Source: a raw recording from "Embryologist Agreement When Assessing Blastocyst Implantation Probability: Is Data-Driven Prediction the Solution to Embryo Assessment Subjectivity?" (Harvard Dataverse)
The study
The deposit holds 143 transmitted-light time-lapse recordings, each of one human IVF embryo. Its spreadsheets show that embryologists and a model graded the videos for implantation probability. There are no treatment or control groups, and this embryo's grade and outcome are not given.

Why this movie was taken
It is one recording of many, collected for embryo assessment and not chosen for a particular event, so it may be uneventful. One living embryo sits in a round microwell of a time-lapse incubator (EmbryoScope-type, inferred); the large ring is the well wall. Grey is label-free transmitted light at one focal plane, so out-of-focus parts may be unclear. There are 466 frames, about 15.0 min apart (slightly uneven), from 1.4 to 118.0 h on the instrument's clock; frame 100 = 26.3 h, 200 = 51.4 h, 300 = 76.4 h, 400 = 101.4 h. Clock zero is inferred to be insemination. Pixel size, insemination method and culture conditions are unknown; no treatment is recorded. Made from compressed MP4, shrunk from 500 to 360 px, corner labels blanked, one fixed linear contrast, no registration. Abrupt whole-field shifts of position, focus or brightness are probably instrumental.

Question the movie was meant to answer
What does this embryo do over the recorded period, when, and what could an observer use to assess it?

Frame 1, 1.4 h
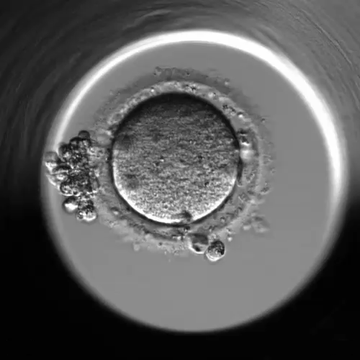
The system is a single human egg, probably just inseminated, filling most of its glycoprotein shell, the zona pellucida. In human eggs generally, sperm entry triggers calcium oscillations that release cortical granules and restart meiosis II. The egg then expels a second polar body, and two pronuclei form, meet and break down before the first cleavage at about a day. Maternal mRNA and protein run the early divisions, the embryo's own genome takes over mainly around the four- to eight-cell stage, and compaction and blastocyst formation follow. The recording tests whether, and how punctually, this embryo passes these steps.

At present the egg is one undivided, round cell with evenly granular cytoplasm and no discernible pronuclei, as expected at 1.4 h, so fertilization cannot yet be confirmed. Its membrane lies close to the zona, leaving little perivitelline space. A small body beside the egg, within the shell, may be the first polar body, but granular material in and around the zona makes this uncertain. A clump of rounded cells and a separate pair outside the zona are probably residual cumulus-corona cells, which nourished the egg in the follicle. Their sparseness suggests the egg was stripped, perhaps for sperm injection, though the method is unrecorded.

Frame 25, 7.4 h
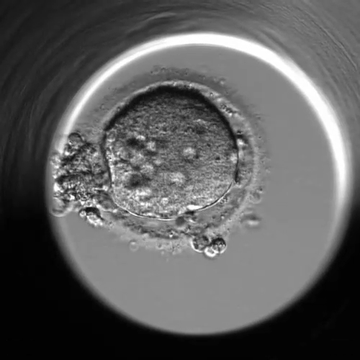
The egg is still a single cell, but its cytoplasm is reorganizing unevenly. Faint mottling by 3.4 h becomes a group of rounded light and dark patches by 5.4 h, concentrated in the half facing the large cumulus clump, and these are clearer and more widespread by 7.4 h. Activated human eggs do redistribute organelles by cytoskeletal transport, but patches this coarse and numerous suggest vacuoles or smooth endoplasmic reticulum aggregates. Neither is confirmed, and single-plane focus limits the reading. They are too many and too ill-defined to call pronuclei.

The cortex facing the clump flattens from about 2.4 h and is slightly indented by 7.4 h, so the egg loses its round outline. Local cortical tension or a constraint from the zona could explain this. A small pit-like feature persists at the egg margin near the small cumulus group, but no second polar body is unmistakably expelled, so fertilization remains unproven. The cumulus cells stay active or are deteriorating, as the clump loosens and rearranges beside the zona.

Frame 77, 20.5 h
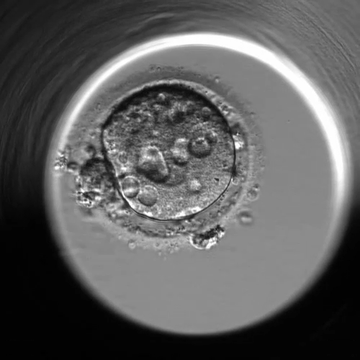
The egg is probably becoming vacuolated, with many small compartments giving way to fewer, larger ones. The earlier patches sharpen into discrete spheres by 9.7 h and are numerous through 13.9 h, which favours vacuoles over the diffuse smooth-ER aggregates considered before. Between 16.2 and 18.2 h their number falls through fusion. Two spheres on the clump-facing side abut at about 17.5 h, join across a waist by 17.7 h and round into one irregular body, about a quarter of the egg's width, by 18.2 h. In human eggs, vacuoles are thought to arise from membrane vesicles or fluid uptake, and large ones can displace the spindle or cleavage furrow.

Pronuclei are normally visible around 16 to 18 h. Some spheres approach pronuclear size, but none forms a convincing pair with nucleoli, so vacuoles could be masking or mimicking them. Fertilization remains unproven, and the egg is undivided at 20.5 h, which is not yet late. The flattened cortex persists, while both cumulus groups shrink and darken, probably dying.

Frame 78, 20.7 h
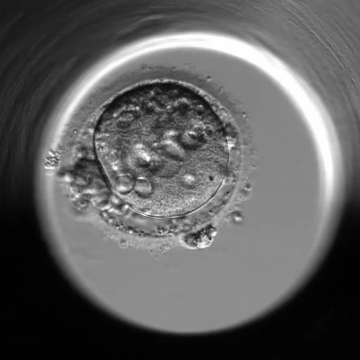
The egg has not visibly advanced in these 15 minutes. It remains one undivided cell, with no cleavage furrow, newly expelled polar body or convincing pronuclear pair. The main internal bodies can still be matched, including the two spheres beside the flattened cortex and the large irregular body near the centre. This suggests that these compartments are stable over minutes and that their consolidation is slow.

The central bodies look different in outline and the cortex facing the cumulus clump appears a little rounder. However, the whole well shifted and focus changed, so neither is good evidence of vacuole fusion or cortical relaxation. The clump is blurred by the same focus change, so this step adds nothing about whether its cells are dying. Fertilization remains unproven.

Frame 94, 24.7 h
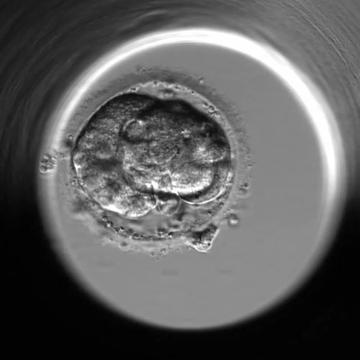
The egg has entered cleavage, with its first furrow appearing between 23.2 and 23.5 h. Beforehand, it becomes rounder, probably through mitotic cortical stiffening, and its cytoplasm clears to leave fewer, smoother spheres. A curved boundary then cuts off the side facing the cumulus clump. A dark line crossing that side by 24.0 h could be a second furrow, meaning division directly into three, perhaps on a multipolar spindle. It is less distinct at 24.7 h, however, and lies level with the out-of-focus clump, whose shadow is a simpler explanation. The exact cell number is therefore uncertain. The clump-facing cell looks small at first, but by 24.7 h its outline spans nearly the height of the former egg, so unequal size is not established. The cleavage is nevertheless irregular, with a creased, granular zone in the other cell and small rounded fragments at the cleft.

The largest sphere seems to persist through furrowing and stays beside the new boundary. This favours a vacuole, as pronuclei normally break down before cleavage. Division shows that the egg has activated, but without convincing pronuclei normal fertilization remains unproven. An onset near 23 h is somewhat early for human embryos.

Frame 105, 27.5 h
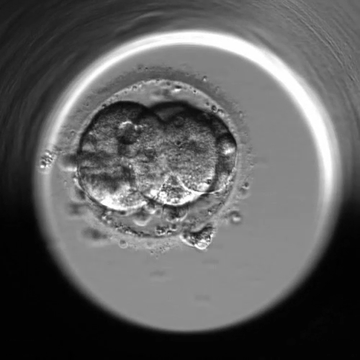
The embryo is reshaping its first division products, and the large cell away from the cumulus clump now seems to be partitioned. A curved boundary appears within it around 26.5 h. By 27.5 h this meets a notch in the upper margin and a granular, wedge-shaped cleft opposite, outlining two overlapping rounded cells. This comes only about 4 h after the first furrow, too soon for an ordinary second cell cycle, which usually takes about 10 to 12 h in human embryos; intervals of 5 h or less are scored as direct cleavage [PMC5132229]. It probably reflects delayed or multipolar cytokinesis, or cells already separate and sliding into view, so chromosome segregation is suspect.

On the clump-facing side, the dark line sharpens at 25.2 h and then breaks into blurred bands within a single rounded outline. That favours one cell with the out-of-focus clump showing through it, though overlap could hide a junction. At least three large domains are likely now, with a paler lobe at the opposite edge and small fragments in the cleft. The large sphere persists near the cell boundary, still favouring a vacuole, but which cell owns it is now unclear.

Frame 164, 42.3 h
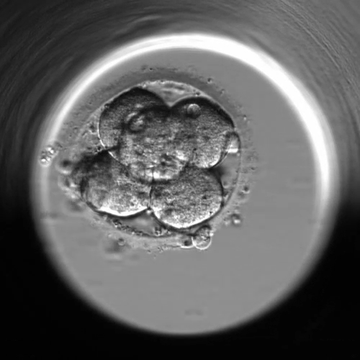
The embryo has completed another round of cleavage, between 34.3 and 34.5 h, and has then held at about five large cells. Until 34.3 h it keeps two main lobes, with a narrow granular domain wedged under the lobe away from the cumulus clump. Both lobes then divide within about 15 minutes: four rounded cells surround a fifth overlapping them, and these remain traceable to 42.3 h. The round falls 11 h after the first furrow, a normal human cell-cycle length, so the cycle clock seems intact and well synchronized despite irregular cytokinesis. Five cells rather than four fits three precursors, of which the wedged domain probably did not divide and rounds out as a cell of its own by about 37 h, although a sixth cell could be hidden. Later movement is mostly settling and rounding, probably during interphase.

The large sphere sharpens before division and seems to persist afterward, near the overlap of two cells, supporting a vacuole; a smaller one becomes clear in a neighbouring cell. The rounded fragment in the cleft disappears from view between 37.3 and 39.8 h, perhaps resorbed or merely displaced. No compaction has begun, as expected at this stage.

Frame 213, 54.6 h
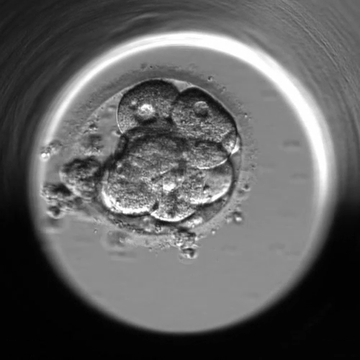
The embryo has gone through a third wave of cleavage, mainly between 48.8 and 50.5 h, after holding at about five cells through 46.3 h. The two large cells farthest from the vacuole-bearing pair and the cell overlapping the centre give way to smaller, overlapping cells, which keep rearranging until 52.6 h and then largely settle. Three dividing cells would give eight, and at least seven seem present at 54.6 h, but overlap prevents an exact count. The interval of about 14 to 16 h since the previous round is plausible for a human third cycle, so the cell-cycle clock still runs despite the irregular start. Other embryos activate their genome around this stage, but nothing here reports it.

Division is asynchronous. The vacuole-bearing pair keeps roughly its earlier size and probably sits out this round, though overlap could hide a daughter. The large sphere, previously of uncertain ownership, now lies clearly inside one of these cells, and its neighbour keeps the smaller one, still favouring vacuoles. Outlines remain scalloped, so the blurred central borders probably reflect overlap, not compaction.

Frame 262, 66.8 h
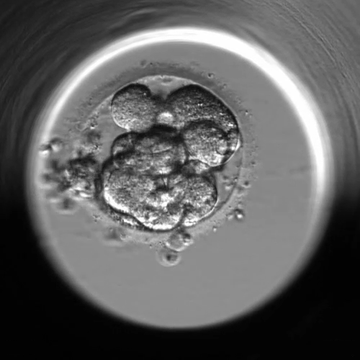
The embryo is in another wave of asynchronous cleavage, but one of the two large vacuole-bearing cells does not visibly complete it. The embryo changes little until 58.6 h. The cell with the smaller sphere then rounds up by 62.3 h, probably for mitosis, yet flattens again by about 63.8 h with no furrow seen. While round it holds about one sixth of the egg's volume, as expected for a cell undivided since the five-cell stage. Failed cytokinesis or a passing cortical contraction could explain this. A distinct rounded cell beneath it at 66.8 h is more likely a neighbour that slid up from 65.6 h than a daughter. Its partner stays large through 66.6 h, then gives way within 15 minutes to a much smaller rounded cell, suggesting a quick division; a profile below it from 66.3 h may be the other daughter.

The smaller sphere drifts to the cell edge by 60.6 h, blurs from view near 62 h and is seen again at that edge by 63.1 h, while the cell is still round. A nuclear envelope should be absent in mitosis, so this supports a vacuole. The large one persists, now at the cleft between cells, so its owner is again uncertain.

Small rounded cells also emerge in the opposite half by 64.8 h. Probably nine or more cells exist, unequal in size. Their deeper clefts show that compaction has not begun, which is not yet late.

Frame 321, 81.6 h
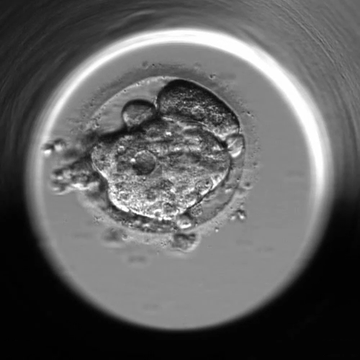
The embryo is compacting into a morula, but only partially. At 69.4 h its cells still have separate outlines; by 71.9 h the clefts are flattening, and by 74.1 h most cells share one smooth contour, with few internal borders visible. In other embryos, E-cadherin adhesion and actomyosin tension drive this step. The onset near 70 h is on time or slightly early.

One large, granular cell, opposite the small cumulus group, stays outside the mass behind a persistent cleft and shows no clear division. By position it is the cell that carried the smaller sphere and rounded up near 62 to 63 h without visibly dividing, so a faulty mitosis may have left it unable to join. Small bodies are also left against the zona. Elsewhere, cells excluded from blastocysts often lacked chromosomes, a pattern attributed to abnormal mitosis [PMC5575028], plausible here but untested.

From 76.6 h the mass becomes less regular and draws out toward the large clump. A bulge beside the excluded cell at 79.1 h is a distinct round body by 81.6 h, probably a small cell or fragment being extruded, or a cell rounding for mitosis. The large sphere seems to move from the cleft into the mass, consistent with a persistent vacuole; it is not convincing as a blastocoel.

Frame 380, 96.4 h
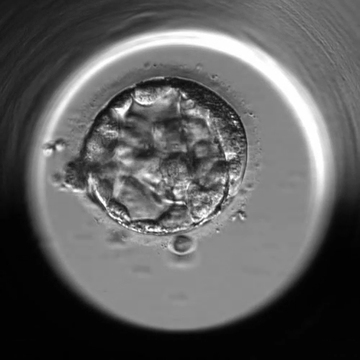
The embryo has become a cavitating blastocyst, with fluid spaces opening around 90 to 91 h and expanding rapidly by 96.4 h. At 84.1 h its outline is scalloped again, through renewed division or partial decompaction, but by 86.7 h it is a smooth mass. Clear spaces first appear on the side away from the excluded cell; by 93.9 h large pockets lie at opposite sides, and by 96.4 h the embryo fills the zona. In other embryos, outer cells seal tight junctions and pump sodium inward, drawing water through aquaporins. These pockets are probably coalescing into a blastocoel, bordered by flattening presumptive trophectoderm. A granular cluster may be inner cell mass, but this is uncertain.

The excluded cell is pressed into a crescent against the zona and apparently not incorporated. The large sphere stays distinct at the mass's edge as cavities form elsewhere, supporting a vacuole, and by 94.9 to 95.6 h it lies inside a wall cell beside the large clump, so its bearer has joined the epithelium. The body I thought might be extruded is no longer separate by 84.1 h, so it was more likely a cell that rounded and rejoined. Cavitation is on time or slightly early despite the irregular cleavage.

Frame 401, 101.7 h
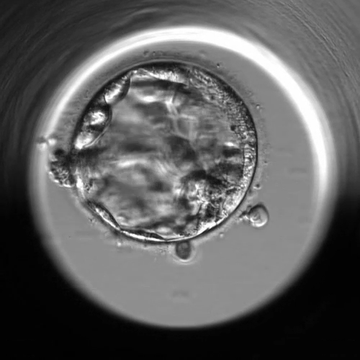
The blastocyst is expanding, probably as trophectoderm keeps pumping ions inward and water follows. Its diameter grows by roughly 12% between 96.4 and 101.7 h, or about 40% in volume if it is near-spherical, and the zona looks stretched thinner. The separate pockets give way to one broad, clearer cavity from about 98 to 99 h. No collapse is seen, suggesting that the epithelial seal is holding.

The wall cells flatten into thin profiles joined at pointed junctions, as expected of trophectoderm. Those near the large clump stay thicker. One still holds the large sphere, distinct at 97.7 to 99.4 h; the rounded body in the same wall region at 101.7 h is probably that sphere, though a nucleus is possible. The granular cluster persists and becomes confined to the wall near the small cumulus remnants, strengthening its reading as inner cell mass, though cell number and quality cannot be judged.

The excluded cell is squeezed into a thinner granular crescent. By 101.7 h a rounded body appears outside the zona beside the cluster, where small debris lay. It may be a swollen cumulus remnant, but a small herniation through the zona is possible; hatching is not established.

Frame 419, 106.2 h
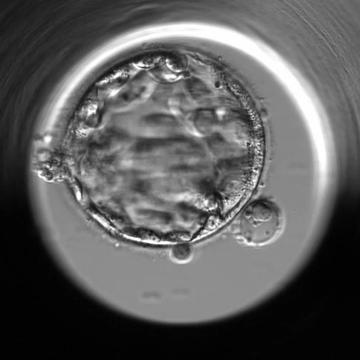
The blastocyst is still expanding, probably because trophectoderm ion pumping keeps drawing in water. Its diameter grows by about 8 to 9%, or roughly a quarter to a third in volume if near-spherical. The zona becomes a thin rim, and no collapse interrupts this growth, so the epithelial seal is holding. Wall cells spread thinner around much of the cavity, but a few near the large clump bulge inward and look rounded by 105.5 to 106.2 h; mitosis is possible, though chromosomes are not visible.

The granular cluster narrows from 101.7 h to a small bright focus by 104 h and is less distinct afterward. It may be compacting or leaving the focal plane, but my inner-cell-mass reading is now weaker. The excluded cell remains a granular crescent.

The body outside the zona swells steadily from a small lobed form into a clear sphere containing vesicles, about twice its earlier diameter. Trophectoderm herniating through a small breach would fit, but so would hydropic swelling of a dying cumulus cell. Without a visible neck, hatching remains unproven.

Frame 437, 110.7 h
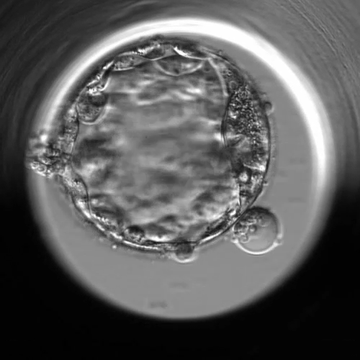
The blastocyst contracts briefly and then re-expands, showing that its fluid balance can shift without lasting failure. It keeps swelling to about 107.9 h, then shrinks abruptly within about 15 minutes. By 108.5 h its diameter is some 7 to 10% smaller and the wall cells are thicker and bulge inward. It then refills to about its earlier size or slightly beyond by 110.7 h. In other blastocysts, brief junctional leakage or actomyosin contraction does this, and continued ion pumping restores pressure.

The excluded granular cell, previously a thin crescent, rounds into a thick lens as the wall yields and stays thick during refilling. A smooth boundary separates it from the cavity, so it probably remains outside the trophectoderm, perhaps fragmenting. Elsewhere the wall re-flattens, except near the large clump, where a plump cell contains a round body, either nucleus or vacuole.

A plump bright cell remains where the granular cluster was, but no clear inner cell mass appears, weakening that reading further. The sphere outside the zona clears, its vesicles gathering on the embryo-facing side, and a smaller neighbour forms a pale bleb. This favours swelling cumulus cells over hatching.

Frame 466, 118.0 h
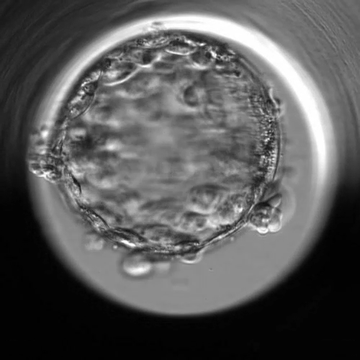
The blastocyst collapses abruptly and then refills, ending as an expanded, unhatched blastocyst. It is still full at 113.7 h. Within the next 15 minutes, by 114.0 h, it shrinks by roughly 15% in diameter and pulls off the zona over much of its surface, including the clump-facing side, and its wall cells round up. The zona recoils too, showing that cavity pressure had been stretching it. A junctional leak or actomyosin contraction probably let the fluid out. Refilling is well advanced by 115.5 h, and growth past its earlier size by 118.0 h implies resealing and continued ion pumping.

The granular excluded cell rounds into a compact body at the collapse, so it is still coherent, then spreads into a thin crescent as the cavity refills. Its smooth inner boundary is lost from view; it may be flattened by pressure or disintegrating. The external sphere stays put when the embryo retracts, then becomes a lobed remnant beside a pale ghost, further favouring a dying cumulus cell over hatching.

Rounded profiles near that sphere could be inner cell mass, but remain unproven. Timely cavitation and recovery count for this embryo. Irregular first cleavage, cell exclusion and the uncertain inner cell mass count against it, as does the collapse itself, which pooled studies link to fewer euploid embryos and pregnancies [PMC10546075].

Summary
A human preimplantation embryo divides without growing, using maternal stores until its own genome takes over, then builds an epithelium that pumps itself full of fluid. Here the egg, undivided at 1.4 h, filled with probable vacuoles by 9.7 h, which fused into fewer, larger ones before cleavage. The first furrow appeared at about 23.5 h but partitioned the cytoplasm irregularly, giving probably three large domains by 27.5 h. Later waves came at 34.3–34.5 h, 48.8–50.5 h and about 62–67 h, so the cell-cycle clock kept running, although one vacuole-bearing cell rounded up near 62–63 h without visibly dividing. Cells compacted from about 70 h, leaving that large granular cell outside. Fluid spaces opened near 90–91 h and formed one broad cavity by about 99 h, presumably through trophectoderm ion pumping and tight-junction sealing. The blastocyst stretched and thinned its zona, contracted slightly at about 108.2 h, collapsed between 113.7 and 114.0 h, and refilled both times. It ended expanded and unhatched, outer wall cells flattened, inner cell mass unproven.

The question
The movie answers this partly. It clearly shows a fertilized-like egg becoming an expanded blastocyst, and dates cleavage (23.2–23.5 h), compaction (69.4–74.1 h), cavitation (90–91 h) and expansion (96.4–118.0 h). An observer could weigh this timely progress and recovery after collapse (114.0–118.0 h) against irregular first cleavage (23.5–27.5 h), asynchronous division (48.8–66.8 h), the excluded cell (74.1–81.6 h), probable vacuoles (9.7–20.5 h) and the collapse itself, which pooled studies link to fewer euploid embryos and pregnancies [PMC10546075]. One focal plane leaves exact cell numbers and inner cell mass quality unsettled, including at 118.0 h. No convincing pronuclear pair was seen, so normal fertilization is unproven, and ploidy and implantation cannot be read from these images.

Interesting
First, the excluded granular cell can be followed back to the cell that carried the smaller sphere. It rounded up near 62–63 h, when it held about one sixth of the egg's volume, flattened again without a visible furrow, and never joined the morula, yet the remaining cells cavitated on time. A failed division may have set it aside, but overlap could hide a daughter, so confidence is moderate. Excluded cells elsewhere often lacked chromosomes [PMC5575028]. Multi-plane tracking, then separate sequencing of the excluded cell, trophectoderm and inner cells, could test it.

Second, numerous internal spheres became fewer before cleavage, with one fusion resolved between 17.5 and 18.2 h. A large sphere probably persisted through cleavage and compaction into a wall cell of the blastocyst, seen there to 99.4 h, and the smaller one was still visible while its cell was rounded. Both behaviours fit vacuoles better than nuclei. Membrane and DNA dyes in research-donated eggs, or electron microscopy, would settle it.

Third, the blastocyst lost roughly 40% of its volume within about 15 minutes, if near-spherical, and largely refilled in about an hour and a half. The collapse is clear; whether junctions leaked or actomyosin contracted is unknown. Tracer dye entry, junction imaging, and myosin or sodium-pump inhibition in research-donated embryos could separate drainage from refilling.

